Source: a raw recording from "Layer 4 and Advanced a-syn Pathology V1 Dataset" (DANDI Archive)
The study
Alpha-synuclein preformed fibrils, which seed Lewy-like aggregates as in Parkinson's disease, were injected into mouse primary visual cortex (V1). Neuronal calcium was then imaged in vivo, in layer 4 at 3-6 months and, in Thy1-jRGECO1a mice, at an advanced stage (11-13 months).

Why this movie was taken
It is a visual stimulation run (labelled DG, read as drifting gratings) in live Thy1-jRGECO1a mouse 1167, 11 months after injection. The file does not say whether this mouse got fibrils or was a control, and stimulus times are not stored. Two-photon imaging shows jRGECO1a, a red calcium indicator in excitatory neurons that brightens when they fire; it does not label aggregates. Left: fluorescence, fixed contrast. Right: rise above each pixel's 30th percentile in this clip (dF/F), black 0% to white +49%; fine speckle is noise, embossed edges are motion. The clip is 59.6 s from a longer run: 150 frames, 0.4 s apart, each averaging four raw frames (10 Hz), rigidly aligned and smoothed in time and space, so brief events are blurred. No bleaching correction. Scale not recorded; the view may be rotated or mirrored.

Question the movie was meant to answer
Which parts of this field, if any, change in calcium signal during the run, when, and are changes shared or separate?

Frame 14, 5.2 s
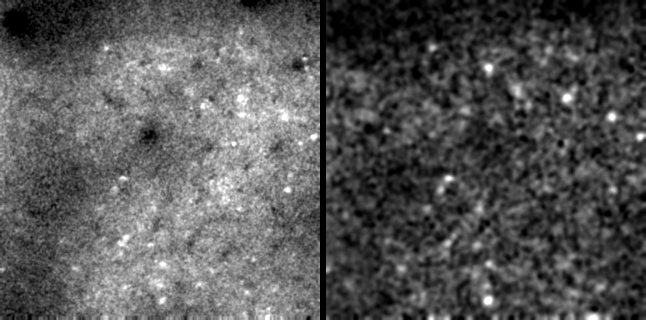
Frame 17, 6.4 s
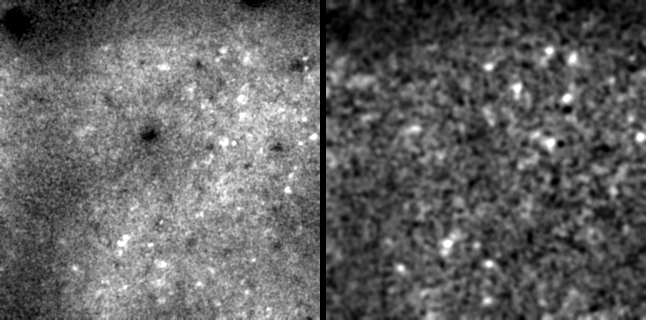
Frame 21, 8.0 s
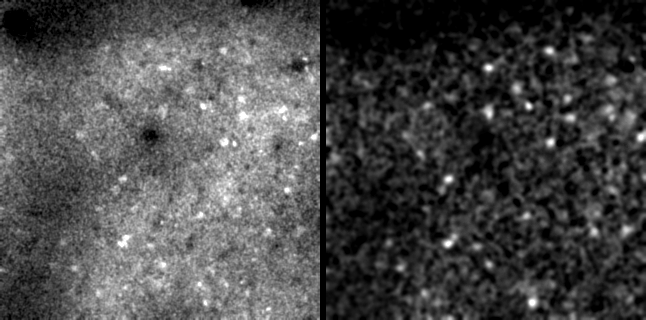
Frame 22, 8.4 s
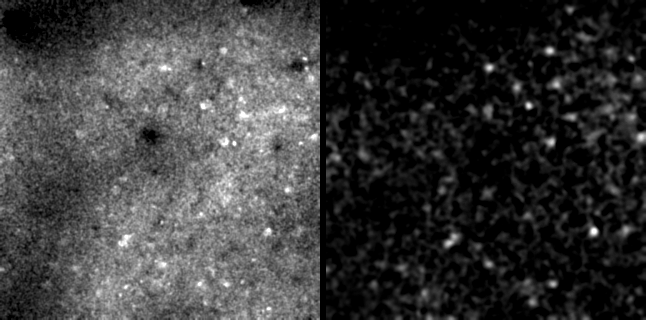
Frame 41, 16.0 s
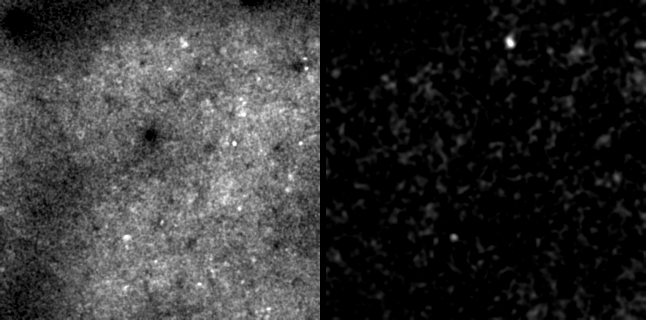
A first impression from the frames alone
The pattern of active sites appears to repeat after about 32 s, as if eight 4 s trials were shown twice in the same order. Seen in the frames and note timings: several separate sites return at the same position about 32 s later. Three upper-right sites lit together at 5.2 s are lit together again at 37.2 s. The lower-left oblique cluster of 6.4-7.2 s returns at 38.8-39.2 s. The lower-right site rising at 8.0-8.4 s returns at 40.0-40.4 s, while its mesh falls both times. The two-lobed upper structure of 15.6-16.0 s returns at 47.6-48.0 s. The ring-like soma right of centre is up at 13.2 and 17.2 s, then at 45.2 and about 49 s. The site toward the right margin is up at 25.2 s and again at 57.6 s. The recurrent soma pairs 2.8/34.8, 14.8/46.8 and 22.8/54.8 s. The notes treat these as cells taking turns and do not mention this repeat. Known: tuned V1 cells respond to the same grating on each presentation. Inference: 32 s is eight 4 s cycles, so a fixed sequence of eight directions would give this, and cell identity in the sequence would indicate preference even without a stimulus log. Exceptions exist: the lower-central structure, the upper-left site and the 51.2-52.0 s group do not repeat, and the soma's 6.8 and 43.0 s events have no strong partner. I found the lag after the fact, and the clip holds less than one full second pass.

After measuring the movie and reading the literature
V1 activity pattern partly repeats after 32 seconds
In one mouse visual cortex recording labelled as drifting gratings, a minority of active spots come back after 32 seconds, most simply because about eight four-second stimuli were shown again in the same order, although no stimulus log confirms it.

Three tests this claim needs could not be run: a stimulus log, a third pass at 64-96 s, and the same field without stimulation. The cause is therefore inferred.

Cells in mouse visual cortex tend to prefer particular stimuli. If stimuli are shown in one order and then again, the same cells should light up in the same order. The first reader saw such a repeat at about 32 s by eye. I tested it on the fluorescence panel, not the displayed dF/F.

The repeat is present in the main movie. The activity pattern resembles itself at multiples of 4 s, most strongly at 32.0 s, above 28 and 36 s. All seven 4 s segments contribute. Shuffling trial order and comparing with neighbouring lags gives p 0.008, or 0.050 if any lag from four to ten trials is allowed. Named sites agree: the two-lobed upper site peaks at 16.0 and 48.0 s, and three upper-right sites near 5-6 and 37 s. Duplicate frames and motion do not explain it, and averaging over about a second cannot make a 32 s return.

It is a minority effect. Of 102 sites chosen without regard to lag, 16 have their best lag near 32 s, against 8.4 expected; the strongest event examined, at 39.6 s, has no partner. One any-lag site test failed.

The lag was found after the fact, so other movies are the fair test. Three of four other stimulation movies lean the same way, none significant alone; pooled p is 0.030, but 0.087 without the second field of the same mouse. Mouse 1215 is negative. The single spontaneous movie has no 32 s pattern peak, though the measure would detect inserted repeats in 5% of blocks. The shift null suggested by the first reader gave mixed results in the replicates and is not clean, because shifting keeps each site's own repeat.

The best explanation is a fixed-order set of about eight 4 s stimuli (about 75%). That they are eight directions is untested, and the 16 s resemblance is also seen without stimulation. Position in the sequence cannot name a preference. Injection status is unknown, so nothing bears on fibrils.

No source paper was found. Nearest is PMC9789112, eight directions in sequential order in mouse V1; PMC8397766 used twelve in order, and Thy1-jRGECO1a cells answer repeated gratings in PMC6181368. The biology is known. What is left is an inferred schedule for unlogged files, which the rest of each 150 s run could confirm.

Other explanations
1. Chance recurrence picked after the fact, about 0.15. For: post hoc lag, seven pairs, any-lag p 0.050 and one any-lag failure. Against: the preset lag, pooled over four other movies, p 0.030.
2. Random or block-shuffled order that happened to repeat, about 0.05. For: less than two passes per clip. Against: the same tendency in three other movies, each weak.
3. Intrinsic slow rhythm or arousal, about 0.02. For: the early epoch is broadly active. Against: frame mean removed, narrow peak on a 4 s comb, none in the spontaneous movie (a different field, one movie).
4. Motion, splicing, averaging or display, about 0.03. Against: no duplicates, motion regressed, displayed dF/F not used. Four-frame averaging and 1-2-1 smoothing blur over about 1 s and cannot create a 32 s return; the excerpt limits the test to seven pairs. My high-pass lowers short lags, so 32 s was compared only with neighbouring lags.
5. Another repeating unit (for example four orientations twice, blanks, other features) remains open and is compatible with the main explanation.

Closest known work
Nearest: PMC9789112 (passages opened): two-photon GCaMP6f in V1 of Shank3 mice, 8 directions at 45-degree steps in sequential order, 4 s gratings with 10 s gray. Same: fixed sequence of eight and tuned V1 cells. Differs: indicator, disease, trial length; order known there, inferred here. Left as new: only an inferred schedule for these unlogged files.
PMC8397766 (passages opened): 12 directions in order, 2 s with 4 s gray, 8 repeats; abstract says grating responses are highly stable across sessions.
PMC6181368 (passages opened): Thy1-jRGECO1a lines, V1 responses to 8 directions, single trials and means of 5; no pathology.
PMC4177405 (passages opened): Thy1-GCaMP6, 4 s blank then 4 s grating, 8 directions.
PMC6448874 (passages opened): 8 directions, five repeats, with a random element mentioned, so fixed order is not universal.
PMC8643497 (passages opened): alpha-synuclein seeding with in vivo cortical imaging; the search for gratings returned no grating passage.

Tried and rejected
Circular shift of sites or blocks (the first reader's null): main p 0.001 and 0.000 on any of eight lags, but the shift keeps each block's own 32 s return and wraps it to 28 s, so it is not a clean null (inference, supported by non-zero null means and negative z at 28 s). On it, 1214 p 0.042-0.055 and 1160 p 0.084-0.100, any-lag 0.29 and 0.53; 536 p 0.000; 1215 p 1.000; three other mice pooled p 0.272; and pooled z is larger at 36 s (5.8) than 32 s (2.4).
Trial-order test without neighbour contrast gave p<=0.0005 in the main movie and mostly <=0.015 in three others, but long lags are favoured by the high-pass; replaced by the contrast.
150-site test: below the any-lag limit; replicates there p 0.104, 0.062, 0.262, 0.968.
Best self-lag of sites elsewhere: 1160 13 of 63 (5.2 expected), 1214 18 of 166 (13.6), 536 5 of 67 (5.5), 1215 3 of 35 (2.9): only 1160 is clear.
Event recurrence in the others: 1214 tops at 32.0 s (9.3%); 536 tops at 23.6 s, 1160 at 43.6 s; the spontaneous movie shows 7.0% at 32 s and 11.3% at 40 s from 73 events, so this measure is not specific.
Subtracting each pixel's 4 s cycle drives 4 s multiples negative (32 s -0.027); only its local contrast kept: main rank 2 of 86, 536 8, 1214 15, 1160 4, 1215 82, spontaneous 42.
Phase of frame mean: no shared phase, no clear 4 s line in the main movie.

